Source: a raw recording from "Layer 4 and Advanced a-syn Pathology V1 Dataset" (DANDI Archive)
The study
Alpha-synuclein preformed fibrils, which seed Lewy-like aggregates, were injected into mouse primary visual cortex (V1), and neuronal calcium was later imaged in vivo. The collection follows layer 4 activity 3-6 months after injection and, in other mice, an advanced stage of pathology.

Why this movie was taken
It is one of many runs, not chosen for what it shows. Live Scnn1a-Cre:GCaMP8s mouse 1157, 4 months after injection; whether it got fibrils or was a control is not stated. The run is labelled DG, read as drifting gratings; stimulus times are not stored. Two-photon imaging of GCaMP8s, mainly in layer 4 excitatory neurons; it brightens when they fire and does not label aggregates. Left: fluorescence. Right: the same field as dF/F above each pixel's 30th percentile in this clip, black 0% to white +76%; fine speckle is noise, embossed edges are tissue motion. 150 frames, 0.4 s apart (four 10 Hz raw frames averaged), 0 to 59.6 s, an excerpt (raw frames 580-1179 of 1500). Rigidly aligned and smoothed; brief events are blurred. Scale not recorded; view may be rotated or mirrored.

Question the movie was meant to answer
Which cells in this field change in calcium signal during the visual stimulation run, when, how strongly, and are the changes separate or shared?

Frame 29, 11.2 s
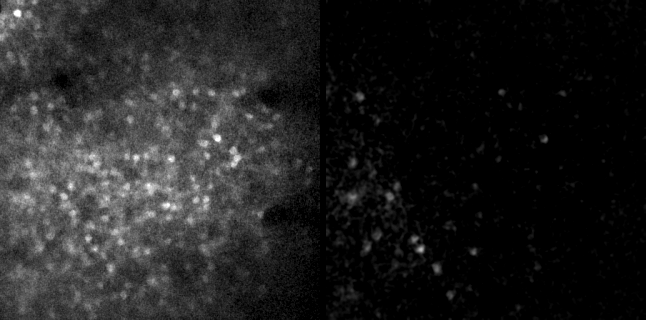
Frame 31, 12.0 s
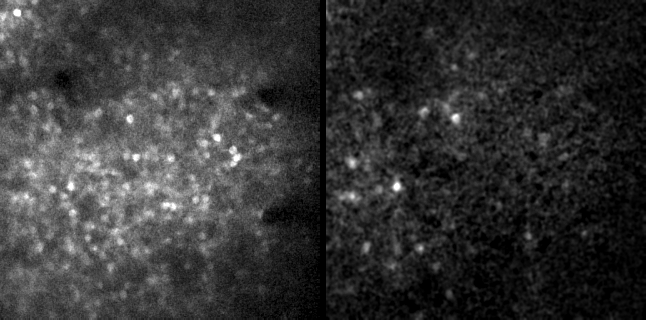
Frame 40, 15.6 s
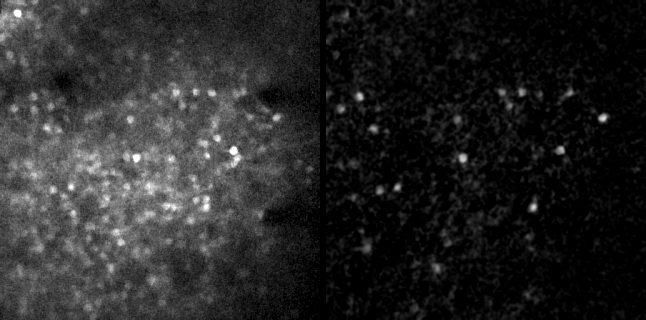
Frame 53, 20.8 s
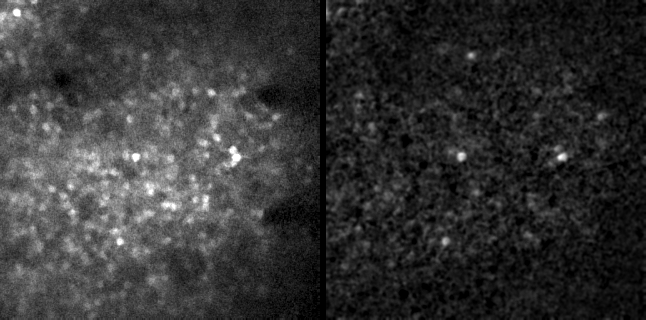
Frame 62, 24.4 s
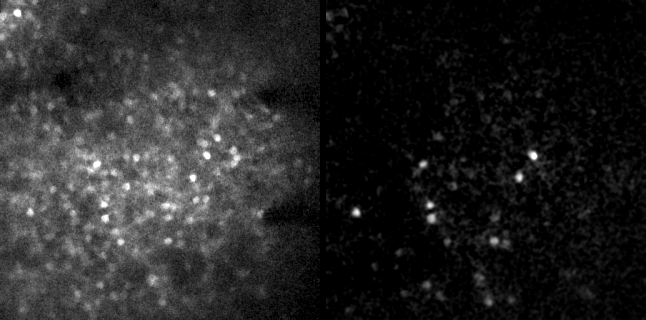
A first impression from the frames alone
Some neurons return to activity after about 24 s, six of the 4 s haze cycles. By eye, several somata appear at matching positions about 24 s apart. In one patch, two touching somata and a lower-edge neighbour are raised at 11.2-12.0 s. The same positions are raised at 33-38 s and partly again at 59.2-59.6 s. A lower-edge soma strong at 22.0 s is strong again at 46.4 s. A neuron beside the bright cluster, up at 24.4-25.2 s, is up again at 48.4-49.2 s. A tuned neuron should not follow every 4 s cycle. If gratings came in a fixed repeating order, it would return only when its preferred one did. That could explain why the haze shows 4 s while single somata did not. There are only about 2.5 possible cycles, onsets are loose by seconds, and the broad recruitment at 44.8 s has no clear match 24 s earlier, so chance selection is a serious alternative.

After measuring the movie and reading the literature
The 24-second return of neurons may be chance
In one minute of mouse visual cortex, 29 of 78 testable neurons rose again about 24 seconds after an earlier rise, but 32 to 35 of 83 did so at 20 to 22 seconds and no other movie showed a significant 24-second return, so a repeating stimulus order is not shown, though a weak one is not excluded.

First, what could not be tested: the stimulus log and the other 900 raw frames are not here, and no second run shows the same cells. So the order of gratings is unknown.

The reader saw neurons in a field of mouse V1, mainly layer 4, come back about 24 s after they first lit up, and proposed gratings in a fixed order of six. The returns partly exist. A left-hand cell rose weakly at 11.2 s, strongly at 34.4 s and again at 59.2 s. A lower-edge cell peaked at 21.6 and 46.4 s. A cell beside the bright cluster was up at about 25 s and again from 46 s. They are not clean: the lower-edge cell also rose at 25.2 and 42.0 s, and an equally timed neighbour did not return. Of 78 cells with an earlier peak, 29 peaked again at 24 s; but 35 of 83 did at 20 s and 32 of 83 at 22 s.

Across 107 active cells the similarity between moments has one broad hump, topping at 0.136 at 23.6 s. Slow groups carry much of the signal. Simulated slow groups without any period often make a hump this high between 12 and 36 s (p 0.38), though less often at exactly 24 s (p 0.037), a lag chosen from these data. This holds for other neuropil settings, with p at 24 s between 0.033 and 0.127.

The 4 s beat is real: 4 of 4 DG runs, 0 of 2 spontaneous runs, at nearly the same phase of each run's clock after a sign correction. The 24 s return is significant in none of the 5 other movies.

How much does that exclude? A six-step order planted in half the cells of a spontaneous movie was plain, 0.28 to 0.49. In 10% of cells it gave 0.105 to 0.142 without passing correction, just like this clip. DG 967 could hide such a plant; DG 1805 would mostly have shown it. This clip also has the largest share of cells repeating at 24 s, 31% against 8-21%. A weak fixed order is therefore possible, about 18%.

I judge slow group activity with chance recurrence most likely, about 65%. Seen: a stimulus-locked beat, slow groups, no corrected 24 s lag. Untested: what drives the groups; state, gaze or ongoing activity are inferences, in line with spontaneous factors mixing with evoked responses in V1 (PMC7728401). Slight focus change is not excluded. The source paper was not found, and with treatment unknown nothing here bears on alpha-synuclein.

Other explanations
1. Fixed repeating order (six conditions, or twelve directions so that orientation repeats at 24 s), weakly expressed. About 18%. For: hump at 23.6 s; one lower-edge cell shows 18, 22, 25 s and 42, 46, 49 s; weak plants look like this clip. Against: no lag-24 signal in DG 1805 and DG 1151, which share the 4 s clock. In 1805 plants in even 10% of cells gave 0.160-0.195 (p 0.01 or less at 24 s), against 0.011 observed. Strong broad expression is excluded by a check.

2. Random or block-random order with chance recurrence of a condition. About 12%. For: isolated similar cycle pairs at differing lags, (2,8), (6,11), (8,14) in main, (6,8) in 1805, (4,8) in 1151. Other lags reach corrected p 0.01 (lag 5, 1805) and 0.047 (lag 4, spontaneous 1157, no gratings). Against: spontaneous movies also give pairs above the shuffle limit; no shared order across runs was established (main against 967 and 1805: p 0.29-0.86 over four settings; 1805 against 1151: p 0.016-0.27).

3. Axial motion changing which cells are in focus. About 5%. PC1 correlates 0.26-0.30 with in-plane shift and 0.26 with a focus measure. The focus measure has autocorrelation -0.14 at 24 s but 0.36 at 20.4 s, which overlaps the hump. Axial motion was not measured directly.

4. Wrong-cell matching. Unlikely for (167,240) and (205,154): independently picked coordinates converged to within 1 px.

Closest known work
Nearest: PMC7728401 (opened, passages): a few latent spontaneous factors mix with evoked responses in mouse V1 calcium data. Same idea as the best explanation; differs in being a model on other data.
- PMC8376248 (opened, passages): coactive groups recur in spontaneous and grating runs; layer 2/3, across weeks, no 24 s lag in the passages read.
- PMC9981605 (opened, passages): random against rotating orientation sequences; nearest to rival 1, but 4 Hz gratings.
- PMC7092962 (opened, passages): about 90% of V1 layer 4 cells respond to gratings, broad tuning.
- PMC5030095 (opened, passages): locomotion responses of layer 4 cells; gratings in random order.
- PMC8643497 (opened, passages): striatal fibrils, more active and synchronous S1 layer 2/3.
Left as new: nothing established.

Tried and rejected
- Per-cell circular-shift null: 13 SD at 25.6 s in main, but similar or larger in every movie, spontaneous included; it destroys co-activity, so it is too narrow.
- Phases printed in a check have the wrong sign. Corrected (4 minus printed), onsets peak at 3.21, 2.94, 2.86, 2.84 s modulo 4 s of run time in the four DG runs.
- Field matching of DG 967 to main failed.
- Shared order across runs by trial number: nothing robust.
- Level-based cycle vectors are dominated by carry-over; lag 6 is -0.07, no peak.
- A check and the later part of a check failed with script errors and were rerun as a check.
- My first report relied on strong plants only; weaker plants showed limited power, so probabilities were changed.

Processing: 0.4 s averaging and rigid alignment cannot by themselves make a 24 s period (inference). Excerpting 60 s of a 150 s run can: it leaves 2.5 periods, so a single recurrence makes a hump. Removing the global mean or neuropil does not create it. The 8-bit contrast saturates in the brightest cells.

